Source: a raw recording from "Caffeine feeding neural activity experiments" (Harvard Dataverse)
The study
Five starved, tethered female Drosophila on an air-supported ball were imaged in 4-min trials before, during and after drinking sucrose alone (one fly) or sucrose with 8 mg/ml (one) or 40 mg/ml caffeine (three). Controls are pre-feeding trials and the sucrose-only fly; trials of one fly are repeated measures.

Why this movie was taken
It is one whole post-feeding trial of high-caffeine fly 2 (starved 21-23 h), starting 19.0 min after the start of its feeding trial (40 mg/ml caffeine + 8 mg/ml sucrose); no feeding is scheduled in it. Top left: two-photon cross-section of the cervical connective (axons between brain and nerve cord), dorsal up (inferred), paired giant fibres at the dorsal midline; pan-neuronal GCaMP6f green (calcium), tdTomato magenta (anatomy); not motion-corrected. Top right: motion-corrected GCaMP dF/F, black 0 or less, blue 40%, red 100%, orange 200%, yellow 300%, white 400% or more; F0 from this trial's dim frames; residual motion can mimic signal, mainly at edges. Bottom: synchronised side view, head right, time-averaged, so moving legs blur and steps are unresolved. 243 frames, 0.986 s each (16 scans averaged), 0-239.5 s; 0.48 µm/px across.

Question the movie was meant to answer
Does calcium activity in the connective's axons change during this trial, where and when, and how does it relate to the fly's behaviour?

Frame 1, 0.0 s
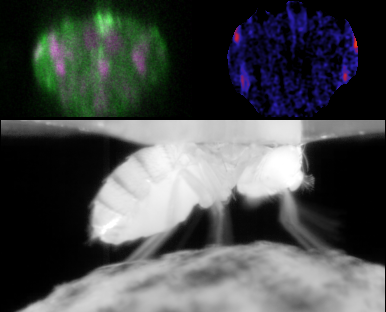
The cervical connective is the fly's neck cable. Descending axons carry commands from the brain to the leg, wing and abdominal circuits of the nerve cord, and ascending axons return information about movement and body state. Here it is cut in cross-section, with the large paired giant-fibre axons, which belong to the escape pathway, flanking the dorsal midline. Spiking opens calcium channels, so GCaMP6f reports each axon bundle's activity with a lag of a fraction of a second, while tdTomato marks the anatomy. Caffeine has several known targets, including adenosine receptors, phosphodiesterases and the ryanodine receptors that release stored calcium. In flies its wake-promoting effect needs dopamine but not the one known adenosine receptor (PMC4751479). A large swallowed dose could therefore alter neuronal firing or calcium handling by more than one route. The trial asks whether that happens about 19 min after feeding began, and whether behaviour follows.

At the start most axons are near their resting calcium level, with dF/F mostly at or below about 40%. The dorsal midline tract is faintly raised, and small lateral patches reach about 100%, though those at the rim could be residual motion. The fly is awake and active: its forelegs, and to a lesser extent its other legs, are smeared by movement, consistent with stepping or foreleg grooming. Its swollen abdomen probably reflects a full crop, though eggs could contribute.

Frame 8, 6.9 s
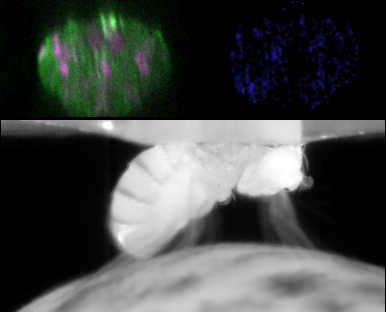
The fly alternates between a brief pause and stepping while the connective stays close to its resting calcium level. At 1.0 s its legs and the ball are nearly sharp. By 4.9-6.9 s the legs are smeared and the ball's pattern is streaked, so the legs are turning the ball, which favours walking over grooming alone as the main activity here. The abdomen flexes downward at 2.0 s, re-extends by 4.0 s and curls again at 6.9 s, its tip close to the ball. Abdominal motor neurons contracting the ventral muscles probably do this, but whether the brain commands it is unclear.

A faint rise spreads across the connective at 4.9-5.9 s, as walking starts, then fades by 6.9 s although the legs are still moving vigorously. No single bundle stands out. Small lateral rim patches come and go, so residual motion remains likely. In other flies, with the reporter restricted to the brain, about 60% of recorded descending axons encoded walking (PMC9605690). A near-quiet map during walking therefore does not mean these axons are silent: pan-neuronal labelling and averaging over 16 scans could hide modest or steady firing.

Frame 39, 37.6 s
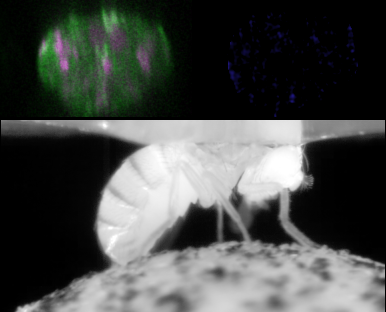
The fly keeps walking in bouts and has paused by the end, while axons across the connective rise only in two single-second flickers. Its legs and the ball blur at 16.8 s and from 19.8 to 35.6 s. At 11.9 s the ball is sharper and the forelegs are partly resolved, suggesting a slowdown. At 37.6 s the ball and several legs are sharp, but blur persists beneath the head, probably from a moving foreleg or the proboscis. The abdomen stays curled for most of this time, its tip near the ball even during the pause, so this posture is not tied to stepping.

The two broad rises come at 20.8 and 34.6 s, exactly when the abdomen extends and the forelegs sweep ahead of the head, and both are gone a second later. Descending drive for that movement could produce them. But the connective shifts with each extension, by more than 2 µm sideways at 34.6 s, and the brightest spots then lie at the rim, so displacement is at least as likely. Between these moments the map is nearly empty, including during walking at 16.8 and 27.7 s, so locomotion alone does not raise it.

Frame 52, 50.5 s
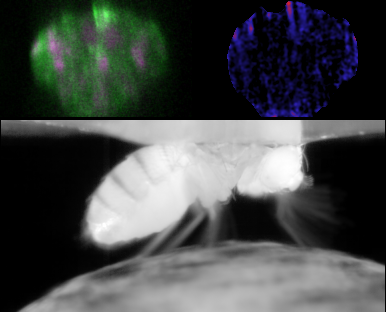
The fly resumes walking after its pause, then changes posture abruptly as dF/F rises across the connective for about a second. Its legs and the ball blur again after 39.6 s, yet the abdomen stays curled until 48.5 s, further separating abdominal posture from stepping. Faint streaks behind the abdomen at 48.5 s suggest a hind leg sweeping backward. By 50.5 s the abdomen has extended clear of the ball, probably as ventral muscles relax or dorsal ones contract, and the forelegs sweep widely in front of the head.

The dorsal midline tract rises first on its own, to about 90% at 44.5 s with the abdomen still curled and the rest of the map sparse. GCaMP6f brightens there more than tdTomato does, so some of this may be activity. At 50.5 s a weak increase covers much of the connective, resembling the flickers at 20.8 and 34.6 s, with spots near 100% at the dorsal midline edge and lateral rim. Descending or ascending axons may be active with this vigorous movement. But the connective has shifted sideways by about 3 µm, probably pulled by the body movement, and the strongest spots lie at edges. Whether the rise persists once the tissue settles will be telling.

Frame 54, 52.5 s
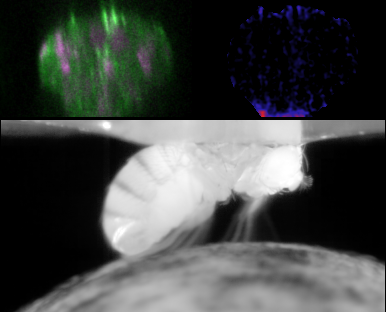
The fly reverses its posture within about 2 s, and the broad dF/F rise fades with it. The abdomen begins curling by 51.5 s and by 52.5 s its tip is against or very near the ball, its base bulging ventrally, probably as ventral muscles shorten and displace the abdominal contents forward. The forelegs come back from in front of the head to beneath it, and the legs keep moving, so the fly has gone from wide foreleg sweeps to what is probably stepping.

The connective's map thins at 51.5 s and is sparse by 52.5 s although the legs are still active, so the rise did not track leg movement in general. GCaMP6f decays fast enough for this to be a brief axonal burst tied to the extension, but displaced tissue settling back explains it equally well. The dorsal midline tracts stay bright in raw GCaMP6f with little dF/F, which weakens the earlier hint of activation there. The one strong signal, about 100% at the ventral edge, lies where the tissue leaves the field, so motion is likely.

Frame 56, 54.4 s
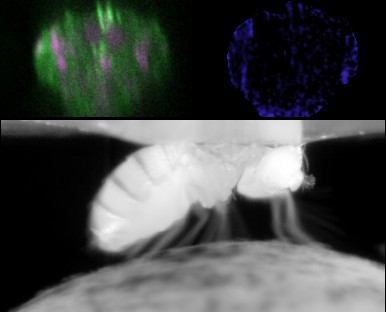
The fly begins uncurling its abdomen again, and this time no broad calcium rise accompanies it. At 53.4 s the tip is still at or near the ball while the ventral bulge at the abdominal base is already shrinking. By 54.4 s the abdomen is longer and its tip has lifted clear, as expected if ventral muscles relax and the displaced gut contents and haemolymph move back. The forelegs shift from behind the head to beneath it, with faint sweeps in front, and the other legs keep moving, probably in stepping.

Most axons inside the connective stay near resting calcium. This weakens the idea that the 50.5 s rise was a burst tied to extension, though that movement was fuller. The ventral-edge signal fades as weak bands appear along both lateral rims. The connective shifts over the same interval, and one band has an unnaturally straight border, so imperfect motion correction is likelier than activation of lateral tracts.

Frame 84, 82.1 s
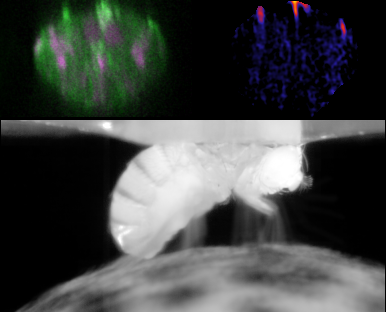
The fly cycles its abdomen between curled and extended many times, and its last curl coincides with the strongest focal dF/F rise so far. The abdomen is extended at 60.4 s, curled by 63.3 s, extended again and fullest at 69.3 s, curled at 72.2 s, extended from 77.2 s, and tightly curled by 82.1 s. The hind legs are then further forward and a foreleg segment has swung out from beneath the head, a whole-body posture change rather than stepping alone.

Dorsal midline axons flicker throughout, reaching about 80-100% at 60.4 and 72.2 s, and weak broad rises accompany the extensions at 61.4 and 69.3 s. After about 73 s the ventral-edge signal disappears and the ventral part of the connective recedes, so the neck tissue probably settles into a new position.

At 82.1 s the midline tract exceeds 200% and two lateral streaks, roughly mirrored across the midline, reach about 100-120%. Caffeine-altered excitability is possible, but the 63.3 s curl had no such foci. Compared with 20-40 s, tdTomato in the midline tract has itself nearly doubled while GCaMP6f has risen about two and a half-fold, so most of this focus is tissue moved into view. A smaller calcium component remains possible, also in the lateral streaks, where GCaMP6f brightens more than tdTomato.

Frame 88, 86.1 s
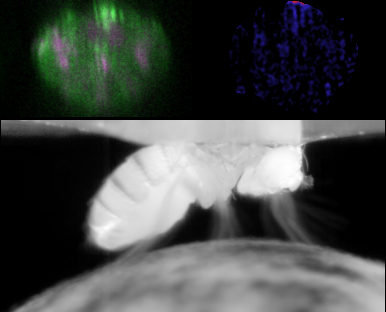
The fly uncurls its abdomen again, while the strong dorsal signal fades unevenly rather than persisting through the movement. The abdomen stays curled at 83.1 s, starts to lengthen at 84.1 s, and has its tip clear of the ball by 86.1 s. Its ventral base recedes, exposing the leg bases, as expected if ventral muscles relax and abdominal contents move back. The forelegs go from folded beneath the head to sweeping in front of it, and the other legs keep moving.

The lateral foci have largely gone by 83.1 s, return weakly as a pair at 85.1 s during uncurling, then vanish, so they are not specific to the curl. The midline focus lasts longer but shrinks to a thin dorsal cap by 86.1 s, although the raw GCaMP6f tract there looks brighter. That mismatch favours shifting, naturally bright axons over a large calcium rise. Weak dF/F across the midline tract still permits modest activity, but nothing here ties it to caffeine.

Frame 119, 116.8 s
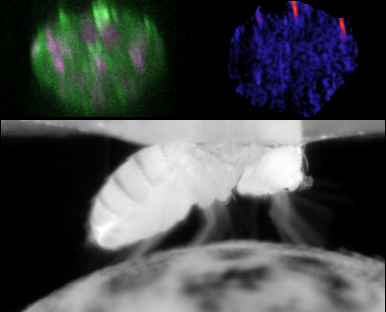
The fly curls and extends its abdomen in turn, while axons inside the connective begin a slow climb away from their resting level. The tip is at or near the ball at 91.0 s, clear by 96.0 s, and curled again from 98.0 to 100.0 s. From 101 s the abdomen is mostly extended, with small dips. The legs keep moving, with wide foreleg sweeps beneath and ahead of the head. The ball blurs at 100.9 s but is sharper at 106.9 and 116.8 s, so walking has probably slowed.

The three dorsal edge foci recur at 93.0 s with the abdomen curled and at 107.9 and 116.8 s with it extended, so they are not specific to curling. tdTomato brightens at the midline too, so displaced bright axons explain at least part of them.

The interior behaves differently. It averages about 5% dF/F before 100 s, rises broadly at 107.9 and 113.8 s, and reaches about 17% at 116.8 s. Over these 20 s the connective's GCaMP6f-to-tdTomato ratio also increases slightly, while tdTomato stays nearly constant. That argues for a modest calcium rise across many axons, although slow drift through the imaging plane could contribute.

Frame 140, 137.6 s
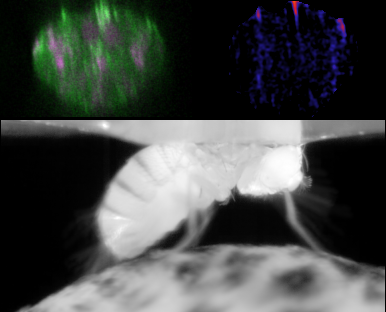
The fly stops, sweeps its forelegs over a nearly still ball, walks, then stops again, while activity in the dorsal axons peaks in the first stop rather than in the walking. The abdomen is curled at 117.8 s. As the ball slows and the abdomen extends at 118.8-119.8 s, the midline tract reaches 200-300% and one dorsolateral streak nearly 190%, the strongest foci so far. At 120.7 s the abdomen is fully extended and the foreleg sweeps are probably reaching or grooming. By 123.7 s the abdomen has curled to the ball, which stays blurred through 134.6 s as the fly walks, with brief extensions at 124.7 and 129.6 s. At 137.6 s the ball has slowed and one foreleg is planted, while streaks behind the abdomen suggest hind-leg grooming.

The midline focus at 118.8 s coincides with an equal brightening of tdTomato, so displaced tissue explains most of it; the dorsolateral streak rises more in GCaMP6f than in tdTomato, leaving room for activity.

The connective's interior drops at 123.7 s, then rises to its highest so far at 129.6 s, about 24%, including the giant-fibre region, before fading to about 6% by 137.6 s. All three foci persist then, so foci and interior rise can separate. Two faint, roughly mirrored lateral bands also run inside the tissue, which fits modest paired-tract activity.

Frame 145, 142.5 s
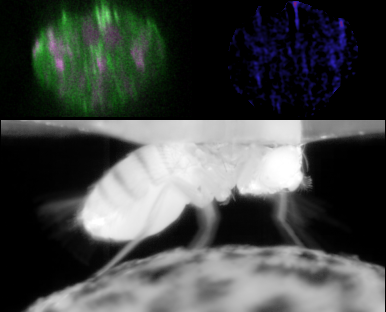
The fly breaks its pause with a brief burst of leg movement, then settles on planted legs with its abdomen lifted. The ball is nearly still at 138.6 s, blurs at 139.5-140.5 s, then sharpens. The abdominal tip leaves the ball at 139.5 s and rises further through 142.5 s, probably as ventral muscles relax or dorsal ones contract. By 141.5 s a hind leg and foreleg bear on the ball while other limbs sweep behind the abdomen and ahead of the head. Flies usually suppress one grooming movement while doing another, so searching or pushing may explain this better than the hind-leg grooming suggested earlier, although averaging could merge alternating movements.

The dorsal foci dip, recover at 139.5 s, and are weak by 142.5 s. Interior dF/F peaks at 141.5 s, after the ball slows, and thins within a second. Faint lateral bands remain at 142.5 s, leaving room for modest paired-tract activity, but neither they nor the brief rise follow leg movement consistently.

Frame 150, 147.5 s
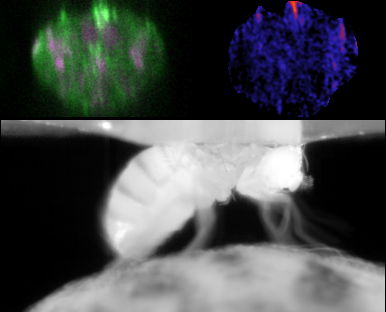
The fly resumes walking and curls its abdomen in two stages, and dorsal dF/F jumps with the second. The ball streaks at 143.5 s as the abdomen starts to drop, and the sweeping limb behind it is gone by 144.5 s. The abdomen then stays partly lowered while the ball keeps turning at varying speed. Between 146.5 and 147.5 s it curls until the tip reaches the ball, probably as ventral muscles contract, and the forelegs fold beneath the head while still sweeping forward.

Across the connective, a weak interior rise starts with the walking at 143.5 s and continues throughout, strongest in the lateral tissue, as expected if descending drive or leg feedback is engaged. Within the final second the midline tract reaches about 150% and paired dorsolateral streaks about 80%, a weaker version of the 82.1 s pattern. Posture-related activity in paired axons is possible, but earlier curls lacked it. The foci lie mostly at the edge, tdTomato brightens at the midline too, and fine raw GCaMP6f structure blurs at the same moment, so neck tissue displaced by the curl remains at least as likely for them.

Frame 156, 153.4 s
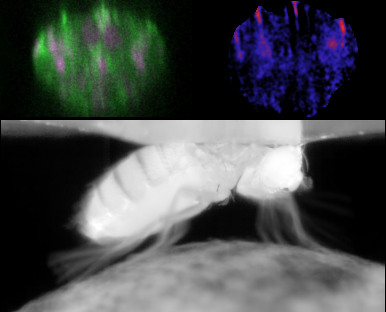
The fly's lateral axon tracts now give the best candidate for real paired activity so far, as its hind legs sweep backward and its abdomen extends. The abdomen uncurls by 148.5 s, curls again to the ball by 150.4 s while walking speeds up, and then lifts clear at 153.4 s. One hind leg has drawn its femur up beside the abdomen by 152.4 s, and limbs fan out behind at 153.4 s as the ball still turns. Vigorous stepping, pushing or kicking could all produce this.

One lateral tract already brightens at 148.5 s. The midline focus weakens by 149.4 s and returns with the curl at 150.4 s, but then narrows as the lateral edge foci strengthen. At 153.4 s two roughly mirrored patches, about 60-70% in their brighter parts, appear inside the connective, where edge artefacts are less likely. GCaMP6f in them is then about a third brighter than at 75-100 s, while tdTomato in the same places is only 2-6% brighter. Displacement or defocus should change both, so calcium entry driven by descending commands or ascending leg feedback is the better explanation, although the midline tissue beside them dims.

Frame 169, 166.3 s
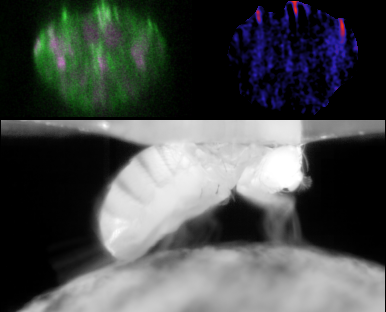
The fly's paired lateral tracts fall silent for several seconds, then flare at 163.3 s to their strongest dF/F so far. They are still raised at 154.4 s, with the abdomen fully extended, and gone by 155.4 s while the ball is turning. The abdomen lowers as the ball slows at 157.4 s and is curled by 160.3 s.

At 162.3 s the abdomen re-extends and the ball blurs strongly as the fly walks; both lateral tracts begin to rise. A second later limbs sweep both behind the abdomen and ahead of the head, and both patches average about 65%, with cores at or above 100%. The midline tract and the rest of the interior rise too. GCaMP6f in the patches is about 50% brighter than at 75-100 s, tdTomato only 3-7% brighter, so a shift or focus change cannot account for most of it. Descending drive for the movement or ascending leg feedback could, and the rise lagging the walking slightly fits either.

By 164.3 s the abdomen is curled and the patches have fallen to about 20%, although the ball still turns. By 166.3 s the tip is at or near the ball, the forelegs are folded beneath the head, and only the dorsal edge foci remain strong. The edge pattern, probably in part displacement, can therefore occur without the patches.

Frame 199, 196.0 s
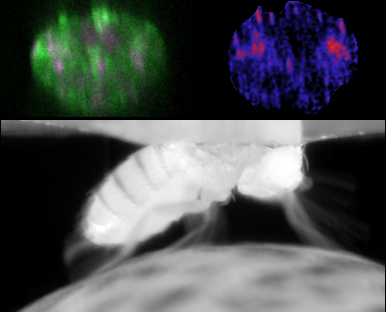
The fly's paired lateral tracts now switch on in repeated bouts, at 167.3-168.2, 179.1-180.1 and 193.0-196.0 s, and return to near rest between them. The fly extends its abdomen for the first bout, then pauses at 171.2-172.2 s with the abdomen partly lowered, and the tracts drop to about 10-20%. It is walking again by 176.2 s, curled, with mainly the dorsal edge foci back. As the ball blurs strongly at 180.1 s and limbs sweep behind the abdomen, both tracts average 45-50%.

The tracts weaken again while the abdomen is extended at 181.1-186.1 s and curled at 188-191 s. At 193.0 s they rise once more, one side more than the other, as the forelegs reach far ahead of the head but before the abdomen has lifted. The rise holds as the ball blurs and the abdomen extends, reaching 50-65% on average and nearly 100% in the cores at 196.0 s. Extension is therefore neither needed nor enough; vigorous limb movement, usually with the ball turning, fits better, through descending drive or ascending feedback.

The midline is dim in several of these frames, so the patches do not depend on it. In the patches GCaMP6f is 20-55% brighter than at 75-100 s while tdTomato is unchanged or slightly dimmer, which makes a repeated tilt or focus shift an unlikely cause.

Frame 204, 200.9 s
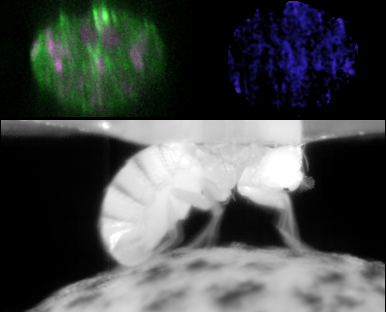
The fly stops its limb sweeps, plants its legs and then curls its abdomen, while the paired lateral tracts return to near-resting calcium. At 196.9 s the ball is sharp and the abdomen still extended, yet the lateral patches have already weakened. They are gone by 197.9 s, as the abdomen is still lowering. Their fall therefore follows the end of vigorous limb movement more closely than the curl, as expected if descending drive or leg feedback stops and GCaMP6f decays over about a second.

The patches remain weakly visible at 196.9 s, when fine GCaMP6f structure has largely returned. While GCaMP6f in them falls by about 20-30% from its 196.0 s level, tdTomato in the same places changes by only a few percent, so recovery from a tilt or focus shift does not explain the drop.

The abdomen reaches the ball by 198.9 s without the strong dorsal foci of earlier curls, so curling alone does not produce them. From 199.9 s the forelegs move again and the ball briefly turns. Weak central dF/F broadens by 200.9 s, but the lateral patches do not return, so modest stepping is not enough to recruit them.

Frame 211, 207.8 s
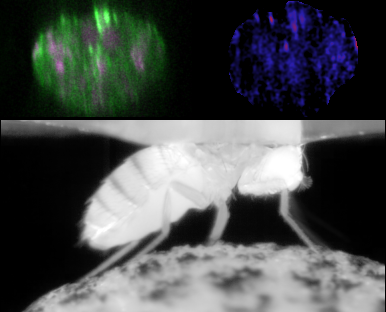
The fly curls, pauses, then pushes into a new extension, while axons at the dorsolateral edges of the connective stay raised for about 5 s across all three phases. Foci near 100% appear at 201.9 s with the abdomen curled and the legs stepping. They persist at 203.9 s, when the ball is sharp, so they need neither ongoing stepping nor movement blur. They remain through 206.8 s as the abdomen uncurls, probably as ventral muscles relax, and the forelegs sweep widely. By 207.8 s the hind legs are planted far back, the ball is nearly still and most foci have faded. Sustained axonal activity could do this, but the foci hug the edge, so tissue held slightly displaced is also possible.

The paired lateral tracts also return in a weaker form. They average about 30-40% at 202.9 s, stronger on one side, with the abdomen still curled and the ball slowing, and again at 205.9 s as the forelegs begin to sweep. They fall to 20-30% by 207.8 s. They are therefore not tied to extension, and can rise without fast walking. Central dF/F is at its highest so far at 205.9 s, so the weak rise is not confined to the lateral tracts, and it outlasts the movement.

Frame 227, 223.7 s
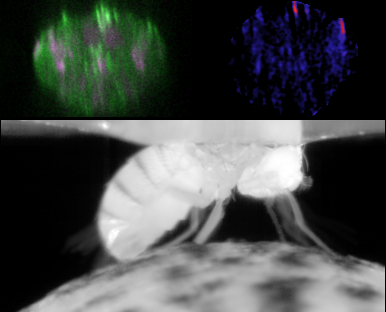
The fly walks in two fast bouts, and axons across the connective rise with the first more than with the second. The ball streaks at 209.8-210.8 s, when dF/F fills much of the interior and both lateral tracts average nearly 40%. The tracts dip, then peak again at 213.8-214.8 s, about 40%, when the ball has slowed but the abdomen is extended and the forelegs still sweep. The second bout, at 220.7 s, brings only a weak broad rise. Descending drive or ascending leg feedback could produce these increases, but speed alone does not set their size.

The dorsal midline and one dorsolateral edge are strongest in the slower phases, at 216.7-218.7 s, with tissue beside the midline dark again. There the connective may be slightly displaced. In the lateral tracts, by contrast, GCaMP6f is 26-35% brighter at 210.8 and 213.8 s than at 75-100 s and tdTomato barely changes.

The tracts are near their low level at 218.7 and 223.7 s, when a limb sweeps behind the abdomen with the abdomen first extended, then curled to the ball. Hind-limb sweeping on its own therefore does not recruit them.

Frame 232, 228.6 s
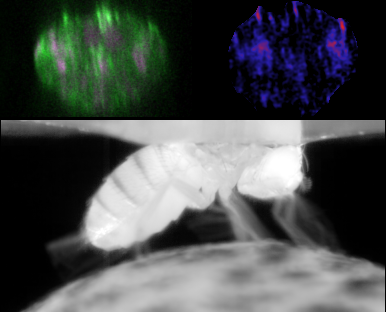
The fly goes from a brief stop into walking with its abdomen lifted, and its paired lateral tracts become active for about 3 s with little visible shift of the connective. At 224.7 s the ball is sharp, the abdomen curled and dF/F sparse, although a limb still sweeps behind, so that sweep alone does not recruit these tracts. One lateral tract rises at 225.6 s as the ball starts turning, before the abdomen clearly lifts. The other side brightens by 226.6 s; both weaken at 227.6 s despite fast walking, and are strong again at 228.6 s, about 60-65% in their brighter parts, with the abdomen extended and a hind leg drawn up beside it.

The early onset argues against the abdominal lift as the trigger. Descending drive for the movement or ascending leg feedback could explain it. The patches lie inside the tissue, the tdTomato anatomy stays nearly in place, and tdTomato within the patches is 4-8% dimmer than at 75-100 s while GCaMP6f is 10-36% brighter. Real calcium entry is therefore much the likelier explanation, even though dark midline-flanking tissue and edge foci persist.

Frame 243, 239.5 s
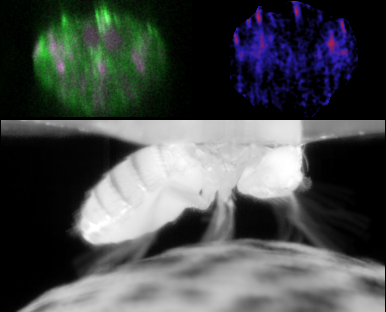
The fly stops, curls its abdomen and then walks with it extended again, and its paired lateral tracts fall and return with the active phases. At 230.6 s the legs are planted and the ball is sharp, with the abdomen still extended, yet dF/F is sparse, so posture alone does not sustain the activity. By 233.6 s the abdomen is curled to the ball on a nearly still ball and the midline focus exceeds 150%, while the lateral tracts stay weak. At 238.5 s the abdomen extends fully and the legs sweep as the ball turns again; the lateral tracts jump to 50-60% on average and stay high at 239.5 s. GCaMP6f there is 36-49% brighter than at 75-100 s at the peak and tdTomato only 1-3%, so this is probably calcium rather than motion.

Descending drive or leg feedback during vigorous movement is a good candidate, though not every such bout recruits these tracts. The midline-flanking dark areas overlap the giant fibres, so quiet escape axons could contribute to them.

The brief rises now ride on a raised floor. Even in pauses the interior stays above its level in the first minute, and the connective's GCaMP6f-to-tdTomato ratio has climbed gradually since about 45 s. Slow axonal calcium accumulation could do this, but so could slow drift in depth, and this trial alone cannot attribute it to caffeine.

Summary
The cervical connective carries descending commands from the brain to the nerve cord and ascending feedback about limbs and body. GCaMP6f reports calcium entering its axons during spiking. For the first minute the fly walked in bouts and curled its abdomen repeatedly while most axons stayed near rest, apart from one-second broad flickers at 20.8, 34.6 and 50.5 s, when the abdomen extended and the connective shifted. Foci at the dorsal midline and dorsolateral edges recurred from 82.1 s and exceeded 200% at the midline at 82.1 and 118.8 s. tdTomato brightened there too, so displaced tissue explains much of them.

Two changes are better candidates for calcium. Interior axons climbed slowly: median dF/F went from about 2% in the first minute to 12-16% after 120 s. On top of this, paired lateral tracts inside the connective flared at 153.4, 163.3, 168.2, 180.1, 193.0-196.0, 210-215, 226-229 and 238.5 s, strongest at 163.3 and 196.0 s (averaging 50-65%, cores near 100%). They fell within a second or two, as when the fly planted its legs at 196.9-197.9 s.

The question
Yes, calcium most probably changes, in two ways. Compare 54.4 s with 163.3, 196.0 and 238.5 s. In the flares GCaMP6f was about 10-50% brighter than at 75-100 s, but tdTomato in the same places stayed within about 8%, and large early shifts of the connective produced no such patches. Over the whole trial the connective's GCaMP6f-to-tdTomato ratio rose by about 19%, also when only still moments are compared, while tdTomato fell by about 4%.

The flares relate to behaviour moderately. After 100 s, lateral dF/F tended to be higher during and about 1 s after faster ball movement (correlation with ball sharpness about -0.4), and pauses at 172, 198 and 230.6 s emptied the tracts. But abdominal extension, limb sweeping or walking alone did not reliably recruit them. Many descending axons, mostly dorsal, and many ascending axons encode walking in other flies (PMC9605690, PMC10076225), so either could contribute.

Caffeine cannot be credited from this movie. Movement-linked lateral rises also occur in the sucrose-only fly at 19 min. The slow climb was absent from the three other trials checked (this fly at 5 min, another high-caffeine fly and the sucrose-only fly, both at 19 min), where the ratio changed by about 3% or less from start to end, but it is one trial and slow drift in depth is not excluded.

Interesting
1. The slow climb and the growing flares developed together. Axons may have become more excitable, or resting calcium may have risen, as caffeine acting on calcium stores or phosphodiesterases could do. Confidence that calcium changed is moderate, that caffeine caused it low. Test: compare tdTomato-corrected trials before feeding, between 5 and 40 min and in more sucrose-only flies, imaging several depths to exclude drift.

2. The abdomen curled to the ball and re-extended about twenty times, with or without walking. It could be probing to lay eggs, excreting, or moving contents of a distended gut. The movement is certain, its purpose is not. Test: track abdominal angle, look for eggs or excreta, and compare unfed and mated or virgin females.

3. The giant-fibre region rose little when the lateral tracts flared, about 12-14% against 40-47%. Escape axons may stay quiet during voluntary movement; confidence is low, because single spikes may be undetectable. Test: record giant fibres electrically, using looming stimuli as a positive control.

